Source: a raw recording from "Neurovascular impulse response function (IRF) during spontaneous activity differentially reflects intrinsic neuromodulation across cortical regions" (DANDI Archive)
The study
Widefield imaging through windows over both hemispheres follows spontaneous activity in dorsal cortex of awake, head-fixed mice. It asks whether coupling between neuronal activity and haemodynamics depends on neuromodulation. Other mice carry a norepinephrine or mutant control sensor; some had noradrenergic receptor blockade.

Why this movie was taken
One of many resting recordings, not chosen for its content; no stimulus. Female Thy1-jRGECO1a mouse, anterior up (may be rotated or mirrored). Left: population neuronal calcium (jRGECO1a). Middle: acetylcholine (GRAB-ACh). Right: total haemoglobin from reflectance (brighter means more blood volume). Same field in each; single cells not resolved. Grey is change from each pixel's clip median: calcium -4.6 to +6.3% dF/F, GRAB -3.0 to +4.3% dF/F, haemoglobin -2.4 to +2.0 uM. Excerpt 0-54 s, 0.3 s per frame; middle and right panels sampled every 0.6 s with one interpolated frame between. Fluorescence is haemoglobin-corrected, but vessel artefacts can remain; no motion or bleaching correction was added. No spatial scale. Body movement (2 s means, median 5.8 mV) was above 10 at 2-14, 16-18, 28-32, 36-38, 40-44 and 50-52 s; pupil was 17-26% of eye diameter, mostly 23-26% at 18-36 s.

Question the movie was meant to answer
How do calcium, acetylcholine and blood volume vary over the cortex at rest, and how do they relate to each other and to arousal?

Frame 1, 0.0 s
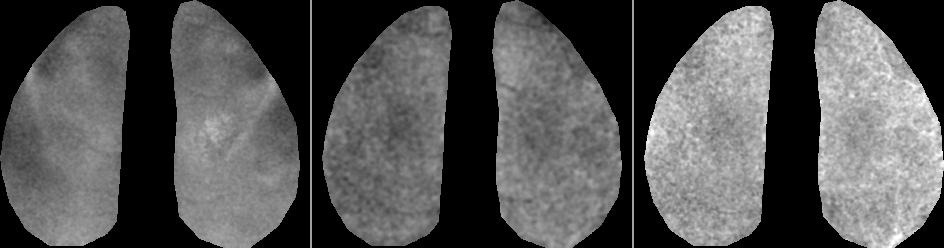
Awake dorsal cortex is being filmed as three coupled systems. Thy1-driven jRGECO1a reports pooled calcium, and so spiking and synaptic drive, mostly in excitatory pyramidal neurons and their superficial dendrites. GRAB-ACh reports extracellular acetylcholine, which in other work comes largely from basal forebrain axons and rises with arousal and movement. Total haemoglobin reports blood volume. Active neurons, interneurons and astrocytes normally dilate arterioles, so blood volume follows calcium by about a second, while neuromodulators can change both neuronal firing and vessel tone. With no stimulus, the recording asks how these spontaneous fluctuations relate to one another and to arousal.

The cortex starts in a quiet, mixed state, just before the first recorded movement bout. Calcium is near its median over much of both hemispheres, a little higher posteriorly but lower in lateral, probably somatosensory, territory on both sides, with a modestly active patch in central cortex, clearer in one hemisphere. Narrow oblique bands at the anterolateral margins appear on both sides and do not follow the main vessels, so they are probably strips of active neurons, perhaps between limb and whisker territory. Acetylcholine is near its median and fairly even, slightly higher in anteromedial cortex. Blood volume is already above its median almost everywhere, without matching high calcium. The vessels may still be dilated from activity before the excerpt, or be following a slower systemic or arousal-related change; one frame cannot tell.

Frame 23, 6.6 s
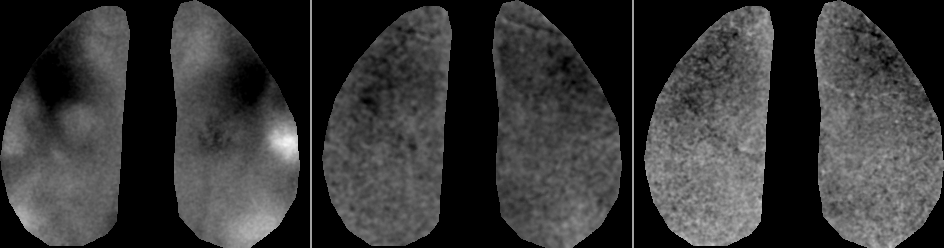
As the mouse begins its movement bout, the cortex releases acetylcholine in a train of brief pulses, strongest in anteromedial cortex on both sides. GRAB-ACh is up there by 1.2 s, spreads across the cortex, peaks at 4.2 s and rises anteriorly again at 5.4 s. By 6.6 s it has fallen below its median, although movement continues, so release does not simply track movement.

Neurons in central cortex, probably limb sensorimotor territory, fire on both sides at 1.5, 3.9 and 5.1-5.4 s, up to twice as strongly in one hemisphere. The 3.9 s burst exceeds the display range and comes as acetylcholine peaks, so movement or arousal may drive both. By 6.6 s this activity has collapsed, anterolateral calcium is deeply depressed on both sides, and a lateral focus, probably sensory, is strong in one hemisphere. The symmetry suggests shared callosal or thalamic drive and withdrawal.

Veins draining to the midline darken at 1.2 and 3.6 s. This could be brain displacement, or the fast venous emptying seen at locomotion onset in other work [PMC11931294]. Blood volume in the tissue peaks near 2.4 s, then falls, most in anterior cortex. The fall is visible by 4.8-5.4 s, before the deep calcium trough, so that trough cannot have started it. Milder earlier calcium lows or arousal-related noradrenergic constriction are possible causes, but norepinephrine is not measured here.

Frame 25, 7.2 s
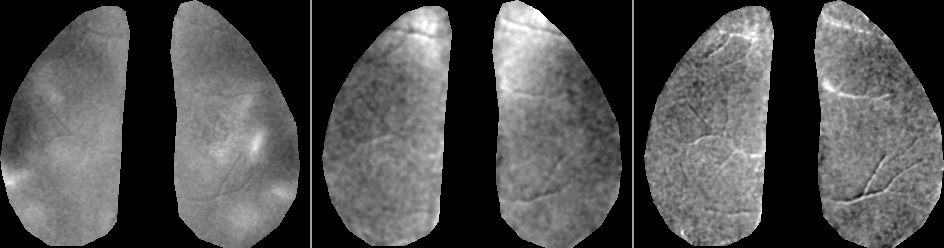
The basal forebrain input probably delivers another brief pulse of acetylcholine to frontal and medial cortex. GRAB-ACh goes from 1.4% below its median to nearly 3% above it in 0.6 s in one anteromedial region, and almost as far in the other, while posterior cortex rises much less and the most lateral cortex stays low. This supports release in bursts within the movement bout, targeted by region. Paired light and dark vessel edges show the brain shifting, which could inflate the signal, but the rise also fills tissue between vessels.

Neuronal activity changes faster still. The bilateral anterolateral calcium trough is gone by 6.9 s, when anterior cortex is briefly active on both sides, and by 7.2 s activity has moved back to central and medial cortex as acetylcholine peaks. The samples are too coarse to show which led. The strong lateral focus also ends; small, differently placed foci follow in each hemisphere, probably reflecting changing sensory input from the moving body.

Blood volume stays low anterolaterally and changes little over the rest of the cortex, as expected if vessels respond more slowly. Anteromedially it returns to its median, but sharp vessel lines appear there at the same moment, so displacement rather than dilation may explain it.

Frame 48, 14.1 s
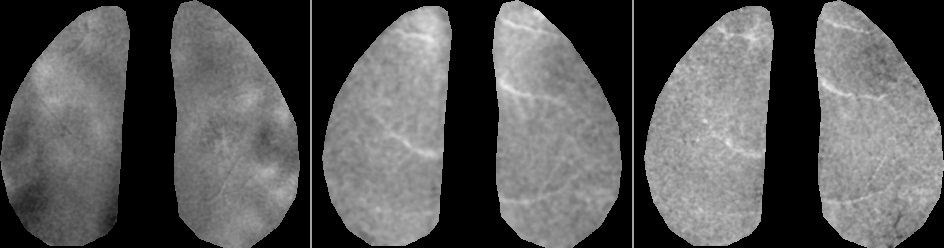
Neurons in central cortex, possibly limb sensorimotor territory, fire together on both sides from 8.1 to 9.3 s, with anterolateral cortex joining at 8.4 s. The core exceeds the display range in one hemisphere and reaches more than half that size in the other. By 9.6 s only a small remnant persists. Weaker bilateral bursts at 11.7 and 12.3 s give way to anterolateral foci by 12.9 s, and lateral calcium is low again in one hemisphere by 14.1 s. This symmetry again suggests shared drive, probably linked to movement.

Anteromedial acetylcholine keeps pulsing: it dips at 7.8 s, rises with the 8.4 s burst, falls to a deep low at 10.8 s although the mouse is still moving, and rises again at 11.4, 12.6 and, most strongly, 13.8 s. The more even part of these rises is less certain, because vessels brighten in both GRAB and haemoglobin.

Blood volume reaches an anterior low at 9.6 s while central cortex on both sides stays 0.3-0.4 uM above the rest at 9.6-10.2 s, consistent with local neurovascular dilation after the bilateral burst. At 12.0-12.6 s it is raised across most cortex, including regions without strong calcium, and by 13.2 s it is back near its median. A global component, perhaps arousal-related or systemic, probably adds to local coupling.

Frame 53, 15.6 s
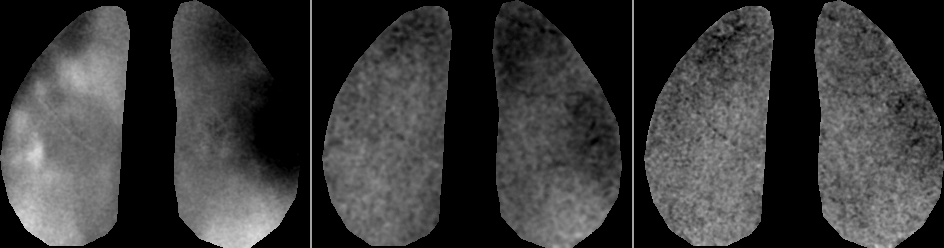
As the mouse enters a brief lull in movement, frontal acetylcholine falls: anteromedial GRAB-ACh goes from raised at 14.1 s to below its median by 15.6 s, more in one hemisphere. Reduced release and clearance by acetylcholinesterase would fit. Vessel bands fade too, suggesting the brain is settling.

Neurons shift from matched to lopsided activity. Lateral calcium in one hemisphere is already low at 14.4 s and deeply low from 15.0 s. Anterolateral foci, probably sensorimotor, fire on both sides at 15.3 s beside depressed lateral tissue. By 15.6 s one hemisphere's lateral cortex is profoundly low, while the other keeps active lateral foci; posterior, probably visual, cortex rises on both sides. One-sided input or local inhibition could explain the split, but GRAB and haemoglobin are also low in that lateral area, so residual motion or imperfect haemoglobin correction may exaggerate it.

Blood volume drops from moderately raised at 14.4 s to below its median by 15.0 s over most of the cortex, favouring a global or arousal-related cause. It then falls further in the withdrawn lateral area, to -1.3 uM against -0.8 uM opposite at 15.6 s. Because lateral calcium fell there first, less local dilation may add to the global fall.

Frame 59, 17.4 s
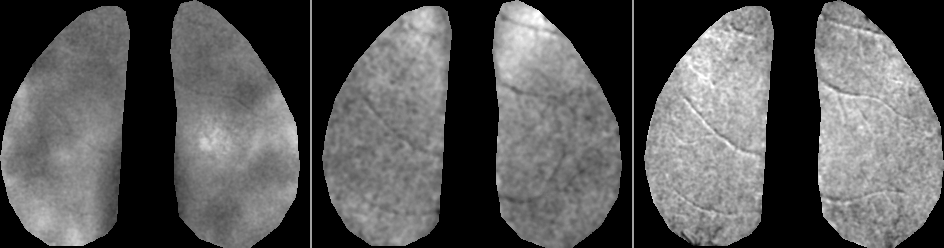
When movement resumes, neuronal activity jumps between regions. Anterolateral cortex fires in a brief bilateral flash at 15.9 s beside lateral troughs, now on both sides. The troughs fill by 16.2 s and the flash fades in one hemisphere, while in the other anterior and lateral neurons stay active to 16.5 s. A central patch stays low in one hemisphere through 16.8 s, then bursts at 17.1 s, with a weaker, diffuse response opposite, and is already fading by 17.4 s. The same small clumps go from low to high, so one local population probably switches from withdrawn to strong drive, perhaps from a limb. Posterior cortex is briefly active on both sides.

Frontal acetylcholine stays low until 16.8 s and is high anteromedially by 17.4 s, more in the hemisphere with the stronger burst. Sampling is too coarse to order the two.

Blood volume is still lowest at 16.2 s over the lateral cortex that had just been withdrawn, and it lags its counterpart there to 16.8 s, which fits delayed local coupling. It rises by 16.8 s, first in anterior cortex of the hemisphere whose anterior activity lasted longer, then widely by 17.4 s. The central burst came too late to start this; dilation after anterolateral activity about a second earlier fits, with a global component probably added. Vessel lines again suggest brain displacement.

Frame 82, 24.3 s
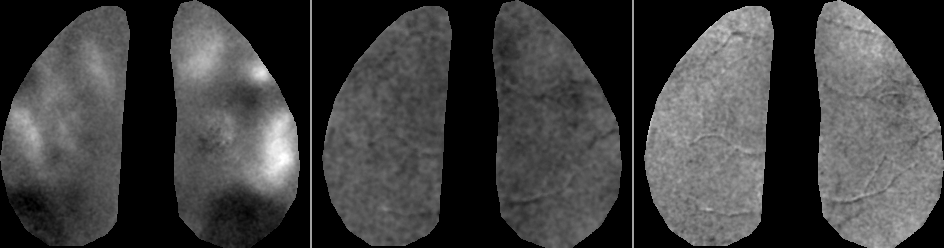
With the movement bout over, acetylcholine drops across the whole cortex and neuronal activity becomes strongly patterned. Central cortex fires again at 18.0 s with an anteromedial acetylcholine pulse. At 20.4 s neurons fire briefly over most of both hemispheres, centrally and anteriorly most of all, together with another anteromedial GRAB-ACh pulse that is fading by 21.0 s. Mean movement is only moderate then, but displaced or emptied midline veins suggest a twitch. GRAB-ACh is low almost everywhere at 22.8 s and, apart from a small frontal rise at 23.4 s, still low at 24.3 s. Haemoglobin changes less, so this probably reflects reduced basal forebrain release. The pupil stays relatively large, so it does not simply follow cortical acetylcholine.

Lateral cortex, probably somatosensory, alternates between activity (18.6 s) and bilateral withdrawal (19.8 s). Anterolateral neurons fire on both sides at 23.1 s; by 24.3 s one hemisphere's lateral cortex is very active, its counterpart weaker, while posterior, probably visual, cortex falls silent bilaterally. In other work, low cholinergic tone favours such large, synchronised fluctuations.

Blood volume dips at 19.8-20.4 s, is raised widely at 21.0-21.6 s, about a second after the broad burst, then returns near its median. It shows no matching rise yet over the active lateral cortex, perhaps because dilation lags.

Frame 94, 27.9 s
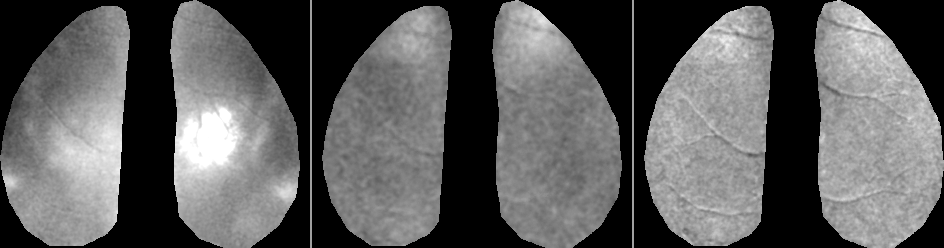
As the next movement bout begins, central cortex, probably limb sensorimotor territory, goes from deep withdrawal to its most extensive burst so far. In one hemisphere this patch is mildly active at 24.9 and 26.1 s, low between them, and darkest at 27.3 s; by 27.9 s it exceeds the display range. The opposite hemisphere rises to about half that level and more diffusely, so shared drive is probably joined by stronger one-sided limb input or motor output. The earlier posterior silence is gone by 24.9 s.

Acetylcholine recovers modestly by 25.2-25.8 s and sinks again over most cortex at 26.4-27.0 s, though one anteromedial region stays slightly raised. It is below its median there too at 27.6 s and rising anteromedially on both sides by 27.9 s. The rise is not focused on the burst, so the two probably share a movement or arousal trigger; sampling cannot order them.

Blood volume rises laterally on both sides, most at 25.8 s, about a second and a half after strong lateral activity in one hemisphere and sooner after a later flash in the other, supporting the delayed dilation suggested earlier. It stays slightly raised anteriorly, following anteromedial calcium foci. No local increase marks the new burst yet, as expected so soon; sharp vessel lines again suggest displacement.

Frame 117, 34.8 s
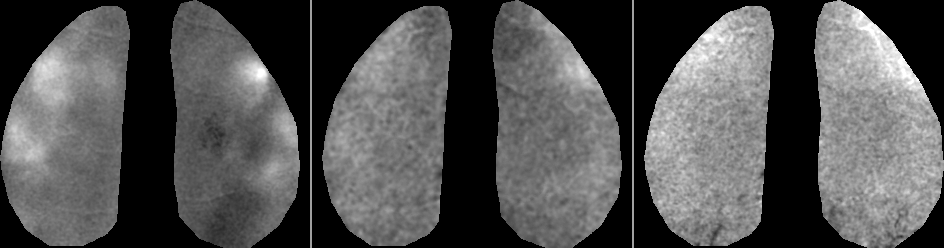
When movement stops, the cortex swings from locally driven firing to a broad, synchronous burst and then withdrawal. Central firing, stronger in one hemisphere, continues at 29.1 s, falls below its median at 30.0 s, when much of the cortex is withdrawn, and returns weakly at 30.6 s. At 32.4 s neurons over much of both hemispheres are active, most strongly laterally. By 33.6 s only one lateral focus stays strong while the central clumps are low, and lateral and anterolateral foci appear on both sides by 34.8 s.

Acetylcholine peaks anteromedially at 28.2 s and stays high through 29.4 s, drops by 30.0 s, pulses again at 30.6 s and is low by 31.2-31.8 s, before the broad calcium burst. This again fits synchrony under low cholinergic tone, although the pupil stays large. The small anterolateral GRAB rise at 34.8 s overlaps calcium and haemoglobin signals, so local release is uncertain.

Blood volume rises widely at 28.8 s, about a second after the central burst, and most over central cortex, somewhat more in the hemisphere that fired more. This fits local dilation added to a global rise. It is below its median by 30.6 s, near it at 32.4 s and widely raised by 33.6 s, fitting delayed dilation after the broad burst. At 34.8 s it is raised anterolaterally, especially where one hemisphere's foci have been firing.

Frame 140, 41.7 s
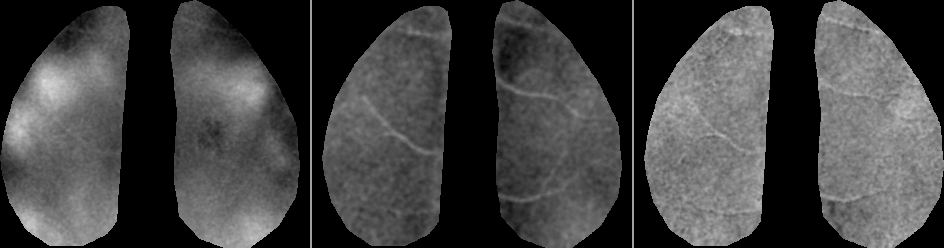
As movement restarts, anterolateral neurons flash on both sides at 35.7 s and central cortex, probably limb sensorimotor territory, follows at 36.0 s with another burst beyond the display range in one hemisphere and a weaker, diffuse response opposite. A very large acetylcholine rise fills anteromedial cortex on both sides at the same sample, not the burst site, again suggesting a shared trigger. Acetylcholine is mostly back by 36.6 s. By 37.2 s central firing has ended too and anterolateral calcium is deeply low bilaterally while movement continues. The burst patch is darkest at 38.4 s; its clumped texture could also reflect uneven indicator expression, so its swings may overstate differences in drive.

With acetylcholine low at 37.8-39.6 s, medial-central cortex falls silent and one hemisphere's lateral cortex fires strongly at 39.6-39.9 s while its counterpart is withdrawn. Central cortex bursts at 40.2 s with almost no cholinergic pulse. Acetylcholine recovers modestly at 40.8 s, then falls by 41.4 s. Anterolateral neurons fire bilaterally at 41.7 s.

Blood volume is the clearest local reporter here. It is raised in one hemisphere's anterolateral cortex at 35.4-36.6 s, where foci had fired repeatedly; slightly raised over the burst site at 37.2 s; and 1 uM higher at 40.8 s over the lateral cortex that fired at 39.6 s than in its silent counterpart. Each fits delayed local dilation, and the one-sided matches argue against displacement or a purely global cause.

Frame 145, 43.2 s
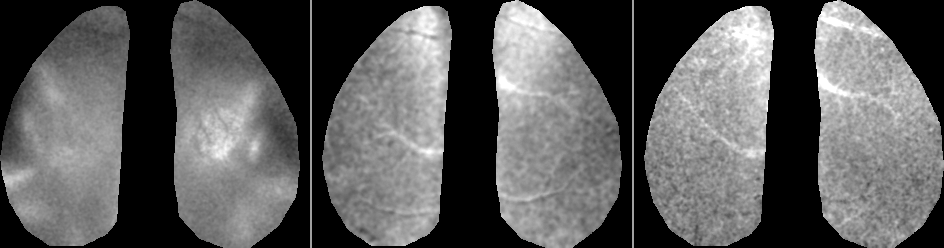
Central cortex, probably limb sensorimotor territory, fires twice within this movement bout, and the pair separates firing from acetylcholine. In one hemisphere the patch goes from below its median to a small, sharp burst at 42.0 s, with almost no response opposite, just when anteromedial GRAB-ACh is low. The burst is gone by 42.6 s, with GRAB-ACh only recovering toward its median, so no visible frontal pulse preceded or accompanied it. Most earlier central bursts came with such a pulse, so this is an exception to a usual pairing: limb input or motor output can probably drive this patch without it.

By 42.9 s the same territory is withdrawn, perhaps through local inhibition, and by 43.2 s it fires again, more broadly and on both sides. Acetylcholine has now surged anteromedially on both sides, too closely in time to order against this second burst.

Blood volume rises anteromedially by 43.2 s, with no clear local increase over the burst site 1.2 s after the first burst. Delayed dilation therefore does not visibly follow every brief, small burst. Because haemoglobin and GRAB rise together, imperfect correction or displacement may inflate the acetylcholine signal.

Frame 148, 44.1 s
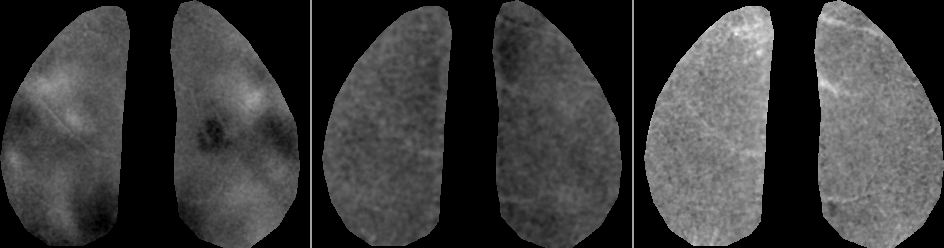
As the movement bout ends, central cortex, probably limb sensorimotor territory, swings from firing to withdrawal in under a second. In the hemisphere that fired more, the broad activity has nearly faded by 43.5 s, a small focus flickers back at 43.8 s, and by 44.1 s the same clumps lie far below their median. Anterolateral neurons fire on both sides and a central focus remains opposite, so this is not global silencing; lost limb drive or local inhibition is more likely. Lateral cortex is also low on both sides, and posteromedial, probably visual, cortex is low, mainly in one hemisphere.

Anteromedial acetylcholine falls from its surge to below its median by 43.8 s, before the deep central trough, and stays low. Blood volume changes less: it is still slightly above its median at 43.8 s, most anteromedially in one hemisphere, and is falling over most of the cortex by 44.1 s. The two signals separate, so haemoglobin alone is unlikely to explain the GRAB fall, though fading vessel bands show displacement contributes. No peak in blood volume marks the burst site, so these small bursts leave no visible local dilation.

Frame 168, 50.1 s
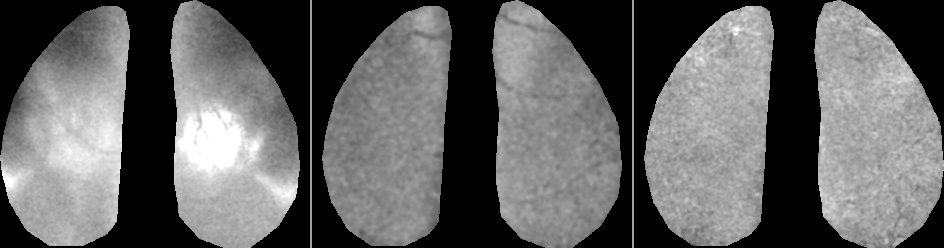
As movement restarts after a quieter spell, central cortex, probably limb sensorimotor territory, fires its largest burst yet. After movement stops, the patch and its counterpart are profoundly withdrawn at 44.4-44.7 s, then the patch flickers on at 45.0 s, bursts at 46.5 s and sinks again, as calcium drops over nearly the whole cortex in a single sample at 47.7 s; a shift of the brain could add to so abrupt a drop. At 48.0 s a spot beside the patch fires while the patch stays low, so neighbouring populations can act separately. By 50.1 s the patch exceeds the display range, with vessels silhouetted over glowing tissue. The opposite side responds broadly and strongly, and lateral foci fire on both sides while anterolateral cortex is only slightly raised. Shared drive, with stronger limb input or motor output on one side, fits again.

Acetylcholine is deeply low everywhere at 45.0 s. It pulses anteromedially at 46.8 s, with the 46.5 s burst, although mean movement is low, and is rising again anteromedially as the largest burst begins.

Blood volume rises strongly in anterior cortex on both sides at 46.2 s. Modest anterior calcium at 45.6 s may contribute, but the rise also follows the fall in acetylcholine and the end of movement, so release from arousal-related constriction is possible. It shows no local increase yet at the 50.1 s burst site, as expected so early.

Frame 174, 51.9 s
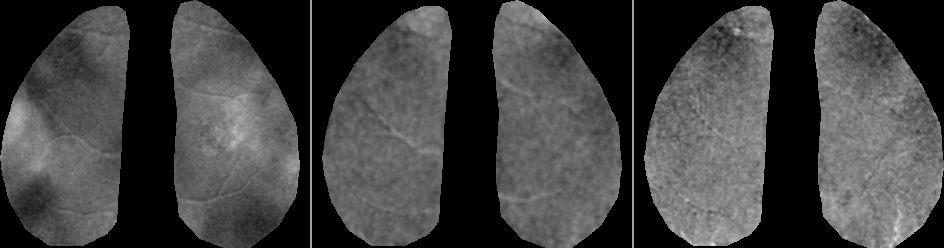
Central cortex, probably limb sensorimotor territory, ends its burst and drops into brief withdrawal while movement continues. In one hemisphere the patch fades through 50.4 and 50.7 s and its core is below its median at 51.0 s, so firing probably falls below its usual level, through local inhibition or lost drive. It recovers at 51.3 s, with a weaker response opposite, and by 51.9 s activity sits mainly on its lateral flank. Posterior, probably visual, cortex falls silent at 51.0 s, recovers, then falls again on both sides, as a lateral focus appears in the hemisphere opposite the stronger burst.

Anteromedial acetylcholine is strong at 50.4 s, just after the burst, low by 51.0 s and partly back by 51.6 s. The largest central burst therefore comes with a large cholinergic pulse, again suggesting a common movement or arousal trigger.

Blood volume is widely raised at 50.4 s, then falls first and most in anterior cortex on both sides, reaching its median by 51.6 s. Anterolateral calcium had not been low beforehand, so reduced local firing does not explain the fall. Anterior blood also declined soon after earlier movement-related pulses, so arousal-related constriction or blood redistribution is possible. No focal increase marks the burst site by 51.6 s; slower dilation remains possible.

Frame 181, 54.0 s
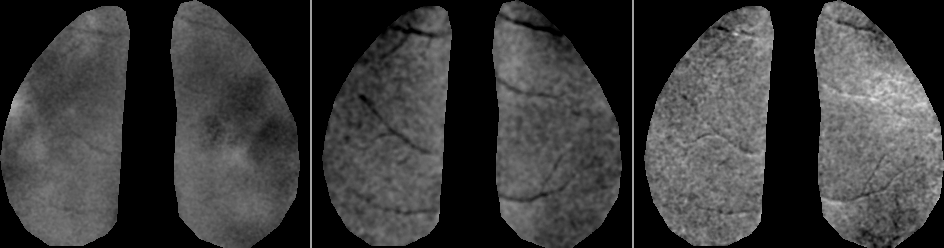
Central cortex falls silent and then fires a moderate burst, stronger in one hemisphere, as acetylcholine drops. In that hemisphere, the core is low at 52.2 s and withdrawal spreads across central and anterolateral cortex by 52.5 s, while lateral foci fire on both sides. Anterolateral neurons recover first, at 52.8 s; by 53.4 s the core fires too, shrinking to its flanks at 53.7 s and ending by 54.0 s. Rebound from inhibition or spread from anterolateral cortex is possible. Movement averages below the bout threshold, so sustained movement is not required, though vessel displacement allows a brief twitch.

Anterior GRAB-ACh is at its lowest in the 53.4 s sample, again separating firing in this patch from frontal acetylcholine release. It partly recovers medially by 54.0 s.

Blood volume then rises focally in that hemisphere's anterolateral cortex by 54.0 s, about 1.2 s after calcium rose there, and ends 0.9 uM above its counterpart, whose anterolateral neurons had been low. This is another one-sided match, like those at 35.4-36.6 and 40.8 s, and it argues against a purely global cause. The burst core shows less increase, perhaps because it fired later.

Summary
Neurons, neuromodulatory axons and blood vessels share this cortex but act on different scales. Pyramidal-neuron calcium changed fastest and most locally, within 0.3-0.6 s. Lateral and anterolateral, probably sensorimotor, cortex alternated between activity and withdrawal, often bilaterally but sometimes on one side (15.6, 39.6 s). A central, possibly limb, patch fired on both sides, usually up to twice as strongly in one hemisphere, at 3.9, 8.4-9.0, 18.0, 20.4, 27.9, 36.0, 46.5 and, most extensively, 50.1 s. It fell far below its median at 38.4 and 44.4-44.7 s. Broad activity at 32.4 s came while acetylcholine was low.

Acetylcholine, probably from basal forebrain axons, rose in brief bilateral pulses, mainly anteromedially (4.2, 7.2, 13.8, 20.4, 28.2, 36.0, 43.2, 50.4 s), and was low almost everywhere at 22.8 and 45.0 s.

Blood volume varied more broadly, falling during early movement (4.8-9.6 s) and rising widely at 12.0-12.6, 21.0-21.6, 28.8, 33.6 and 50.4 s. Focal, one-sided changes also followed local calcium: a fall at 16.2 s and rises at 35.4-36.6, 40.8 and 54.0 s. Astrocytes, interneurons and vessel diameters were not measured.

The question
Largely, for this clip. In 2 s means, anteromedial acetylcholine followed whisking (r = 0.78) and body movement (0.60), as did central calcium (0.67 and 0.69); neither followed the pupil (-0.14 and -0.32). Central calcium and anteromedial acetylcholine rose together (r = 0.63 at zero lag): 15 of 18 central peaks above 3% had an acetylcholine pulse within about 0.3 s. A second recording of this mouse agrees (0.79). Delayed neurovascular coupling is best supported by differences between hemispheres, which cancel global change: lateral and anterolateral blood volume followed calcium by 0.6-1.2 s (r about 0.5), as in the second recording. A global component is added. Blood volume was lower in the 2 s after stronger movement (r = -0.5), and anterior blood fell about 1.8 s after acetylcholine pulses (r = -0.52), though only weakly so in the second recording (-0.2). In other work a global blood component follows pupil-linked arousal [PMC4922613]. Outside anteromedial cortex GRAB and blood volume rose together without delay, so imperfect haemoglobin correction may contribute. Vessel displacement, 0.6 s sampling and a short clip prevent firm causes.

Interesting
1. The central patch swings between strong firing and withdrawal (27.3-27.9, 43.2-44.7 s). This could reflect limb drive followed by local inhibition. The swings are clear, but the cause is uncertain. Uneven indicator expression may exaggerate them, although the imbalance between hemispheres was smaller in the second recording, so fixed expression is unlikely to explain all of it. Filming the limbs while imaging inhibitory neurons, or silencing those neurons, would test it.

2. Acetylcholine pulses usually accompany central bursts but are not needed for them: bursts at 40.2, 42.0 and 53.4 s had no anteromedial pulse. Movement or arousal may usually drive both, with limb input able to drive the patch alone. Confidence is moderate, because displacement and haemoglobin correction affect GRAB. Motion-corrected, uninterpolated imaging with an acetylcholine-insensitive control sensor, plus basal forebrain silencing, would test it.

3. Local dilation is clear in lateral and anterolateral cortex but inconsistent at the central patch, which gained blood after the 27.9 and 36.0 s bursts but not visibly after 42.0 or 50.1 s. Movement-related constriction, perhaps noradrenergic, may cancel dilation there, or coupling may depend on burst duration. Confidence is low from so few events. Event-triggered averages matched for calcium and movement, with norepinephrine and arteriole imaging, would test it.

